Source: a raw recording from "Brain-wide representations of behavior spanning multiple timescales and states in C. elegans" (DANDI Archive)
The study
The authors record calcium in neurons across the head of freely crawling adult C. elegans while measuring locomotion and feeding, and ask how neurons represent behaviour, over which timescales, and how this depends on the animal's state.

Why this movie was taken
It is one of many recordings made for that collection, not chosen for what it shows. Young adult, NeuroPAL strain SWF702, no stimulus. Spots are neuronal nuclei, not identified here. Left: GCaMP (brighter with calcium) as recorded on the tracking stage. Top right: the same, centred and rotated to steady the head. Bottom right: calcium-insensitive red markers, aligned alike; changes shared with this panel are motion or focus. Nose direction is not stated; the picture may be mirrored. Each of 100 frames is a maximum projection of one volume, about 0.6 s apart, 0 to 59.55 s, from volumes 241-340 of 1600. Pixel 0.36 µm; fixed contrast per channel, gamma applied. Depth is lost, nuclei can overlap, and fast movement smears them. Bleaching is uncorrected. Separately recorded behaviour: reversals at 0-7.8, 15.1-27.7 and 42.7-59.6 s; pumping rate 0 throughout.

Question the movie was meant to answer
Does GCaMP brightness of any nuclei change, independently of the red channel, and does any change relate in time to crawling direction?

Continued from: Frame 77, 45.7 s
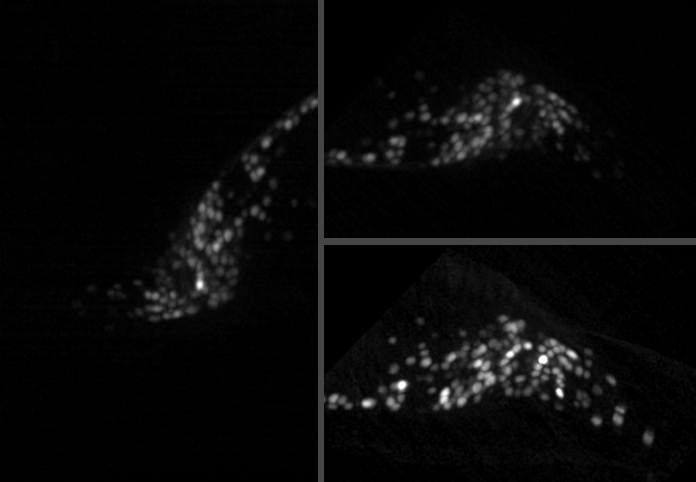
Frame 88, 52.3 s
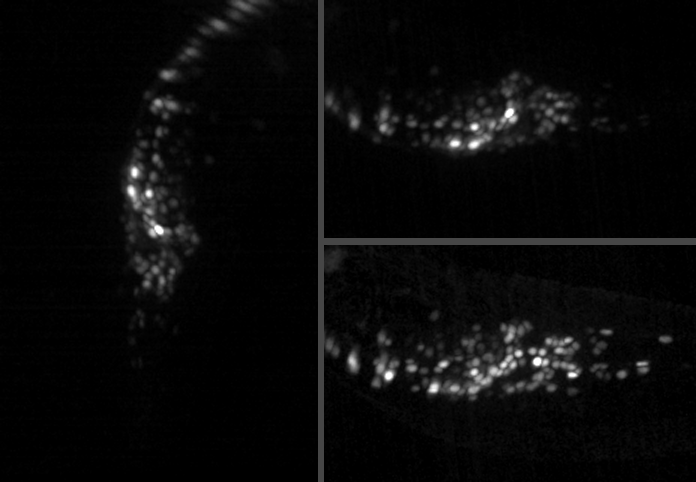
The worm keeps reversing, and its neck bends now travel noseward, as expected for a backward wave. The dorsal curve behind the ganglia reaches them by 46.9 s, a deep ventral bend replaces it from 49.3 to 51.1 s, and by 52.3 s the ganglia flatten as the tissue behind curves dorsally again. Dorsal and ventral neck muscles are probably shortening alternately.

Several nuclei gain GCaMP during this reversal. The red-rich one behind the central nucleus climbs from 0.65 to 1.1 of its steady red signal and stands out from 48.1 s. Two on the presumed ventral side start later, about 6 s after reversal onset, and go from parity with red to nearly twice it by 52.3 s. These are clear calcium rises, and they outlast the ventral bend. The ventral-side pair sits where the row rose late in the previous reversal, so its activity probably builds as a reversal continues.

The central nucleus returns to the display ceiling by 49.3 s and keeps its lead in both postures. In other work, AVA calcium rises with reversal onset, peaks near its end and decays slowly (PMC8439659); the central nucleus behaves like that class, though it is not identified here. The red-poor pair stays dim, as expected of forward-favouring cells.

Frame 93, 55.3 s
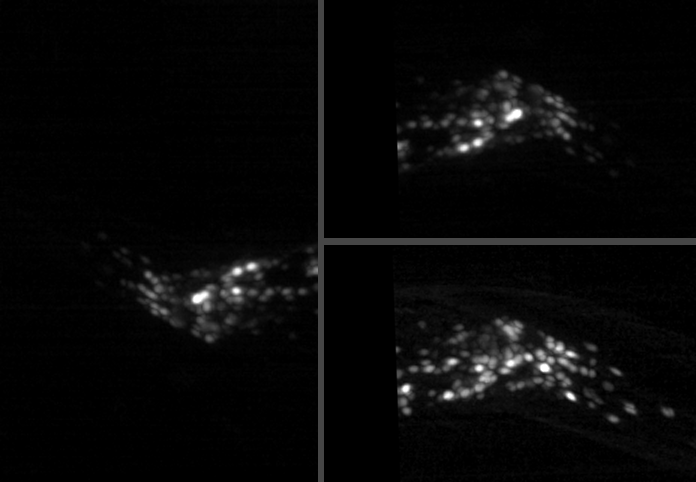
The worm keeps reversing and replaces its dorsal neck curve with a new ventral bend. The dorsal curve still shapes the tissue behind the ganglia at 52.9-53.5 s, while that tissue sweeps sideways fast enough to smear its nuclei. The ganglia straighten by 54.1 s, and by 55.3 s they bend ventrally, with the anterior nuclei angled that way. Ventral neck muscle is probably shortening as dorsal muscle relaxes. The body behind has left the view, so this bend cannot be traced noseward.

The ventral-side pair stays bright in GCaMP throughout this switch, at nearly twice its red signal, and the red-rich nucleus behind the central one holds at about the level of its red. Persistence for about 5 s across opposite bends favours reversal-related activity over bending, although slow decay may contribute. By 55.3 s the pair lags the central nucleus somewhat, but its ratio to red has not dropped, so calcium is probably unchanged.

The central nucleus remains brightest and looks elongated again, as in the ventral bend at 31.3 s, which supports overlap with a neighbour rather than a new rise.

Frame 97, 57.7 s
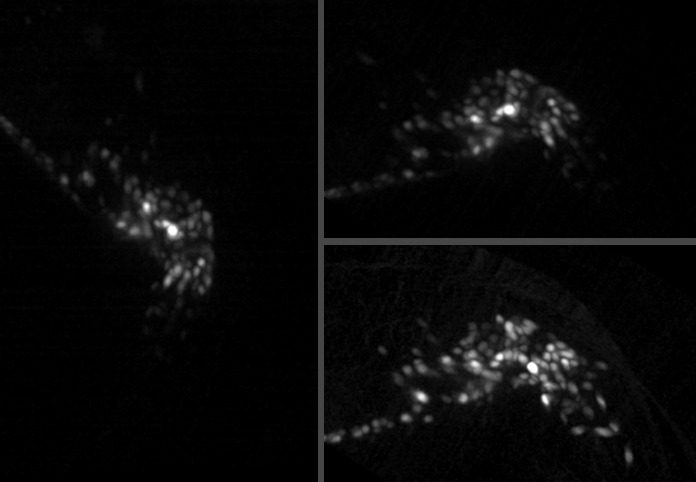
The worm keeps reversing and passes its ventral bend noseward, as expected of a backward wave. At 55.9 s the presumed ventral cord, back in view, curves ventrally well behind the ganglia. By 57.7 s it runs nearly straight, while the anterior nuclei angle more steeply ventrally. Neck muscle behind the ganglia is probably relaxing as ventral muscle further forward shortens. The head and the tissue behind it both swing through roughly a right angle or more, so the worm is also reorienting.

The ventral-side pair dominates its neighbours in GCaMP through 56.5 s, then loses about half its brightness by 57.7 s. Its red signal drops by the same factor as the pair crowds into the inside of the bend, and the ratio stays near 1.8-2. This dimming is therefore motion, depth or blur, and gives no sign that calcium falls before reversal ends.

The red-rich nucleus behind the central one stays distinct at about the level of its red signal, and the central nucleus remains brightest at the display ceiling. All three reversal candidates therefore appear still active about 15 s into this reversal.

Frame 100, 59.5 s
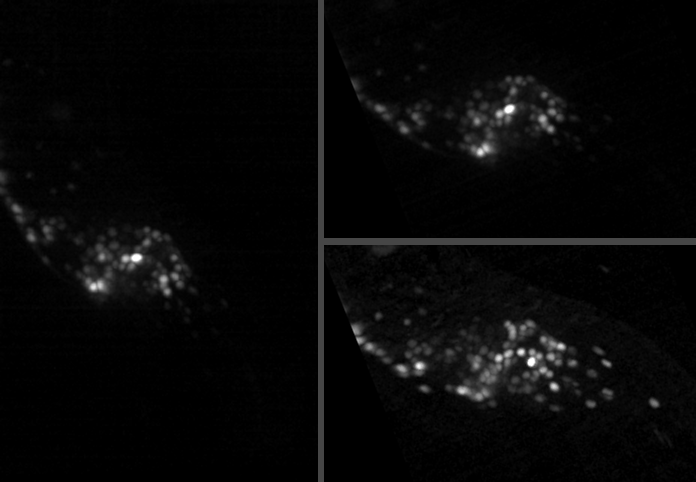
The worm is still reversing as the recording ends, and a dorsal curve follows the ventral bend toward the nose. By 59.5 s the presumed ventral cord bows outward behind the ganglia, which remain arched ventrally but less steeply. Dorsal muscle there is probably shortening as ventral muscle further forward eases.

The ventral-side pair looks brighter again in GCaMP, smeared at 58.9 s but compact and second only to the central nucleus by 59.5 s. Its red signal nearly doubles too, so the ratio only edges to about 2.1 from just under 2. Its calcium has probably stayed high rather than dipped and recovered, through ventral and dorsal curvature behind the ganglia alike.

The red-rich nucleus behind the central one fades, with red equally weaker, and the central nucleus stays brightest. Over the recording, these three sets are high in all three reversals and low late in both forward runs, with lags of a few seconds, while the red-poor pair does the opposite. That is a consistent link to crawling direction in this clip, though only four switches are seen and the cells are unidentified.

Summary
Head neurons set crawling direction and steering, and body-wall muscle carries both out as alternating dorsal and ventral bends. In other work, opposing groups such as AVA and AVB hold reverse and forward states. Here the worm reverses until 7.8 s with a deep head bend at 3.0 s, then turns ventrally, if the trailing file of nuclei is the ventral cord, into a nearly closed loop by 13.2 s. It reverses from 15.1 to 27.7 s, backing out of the loop, then turns dorsally by 29.5 s and undulates forward. From 42.7 s it reverses to the end, its neck bends travelling noseward. Neural activity follows these states with a delay. A central nucleus, a red-rich nucleus behind it and a ventral-side row or pair are bright in GCaMP during reversals, decay slowly in forward crawling and rise again seconds after each new reversal. A red-poor pair behind the central nucleus does the opposite, rising in both forward runs and fading as the worm backs up.

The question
Yes, within this clip. The red-rich nucleus is cleanest: its GCaMP-to-red ratio, on the display scale, is about 1 in the first reversal, 0.7 at 14.4 s, 1.0 at 18 s, 0.4 at 40-43 s and 1.0-1.1 from 52 s. The ventral-side nuclei go from about 2 at 0.0 s to 1.1 at 13.2 s, nearly 2 by 25.3 s, about 1 at 36.1 s and nearly 2 from 52 s. The central nucleus dims to a low at 17.4 s and again at 42.7-45.1 s, recovering within each reversal; the display ceiling hides its true range. The typical ratio of other nuclei shows no such pattern. Bending does not explain it: the signals persist through opposite bends, and the ventral-side dimming at 57.7 s is shared with red. Limits are four switches, projection overlap and no identities.

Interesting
1. Reversal-linked nuclei differ in timing. The red-rich one rises within 2-3 s of onset, the central one over about 3-7 s, and the ventral-side nuclei only after about 6-10 s. The slow ones may report how long a reversal has lasted. AVA, which peaks near reversal end and decays slowly (PMC8439659), is one candidate for the central nucleus. Confidence is moderate. Test: identify them by NeuroPAL and align ratios to reversal onsets across all 1600 volumes.

2. The red-poor pair behaves as a forward-state signal modulated by bending: it sags with the dorsal swing at 38.5 s, recovers with the next ventral bend, yet stays dim in the deep ventral bend at 45.7 s during reversal. Confidence is moderate for direction, low for bending. Test: compare matched bends in both directions, then silence the identified cell.

3. The first reversal ends in a ventral loop, the 12.6 s second one in a dorsal turn. Anterior nuclei, including a red-poor one, brighten beyond red only in the ventral loop, peaking at 13-16 s, and may be ventral-turn neurons. Confidence is low to moderate, with only two turns. Test: score many turns against SMDV, SMDD and RIV activity.

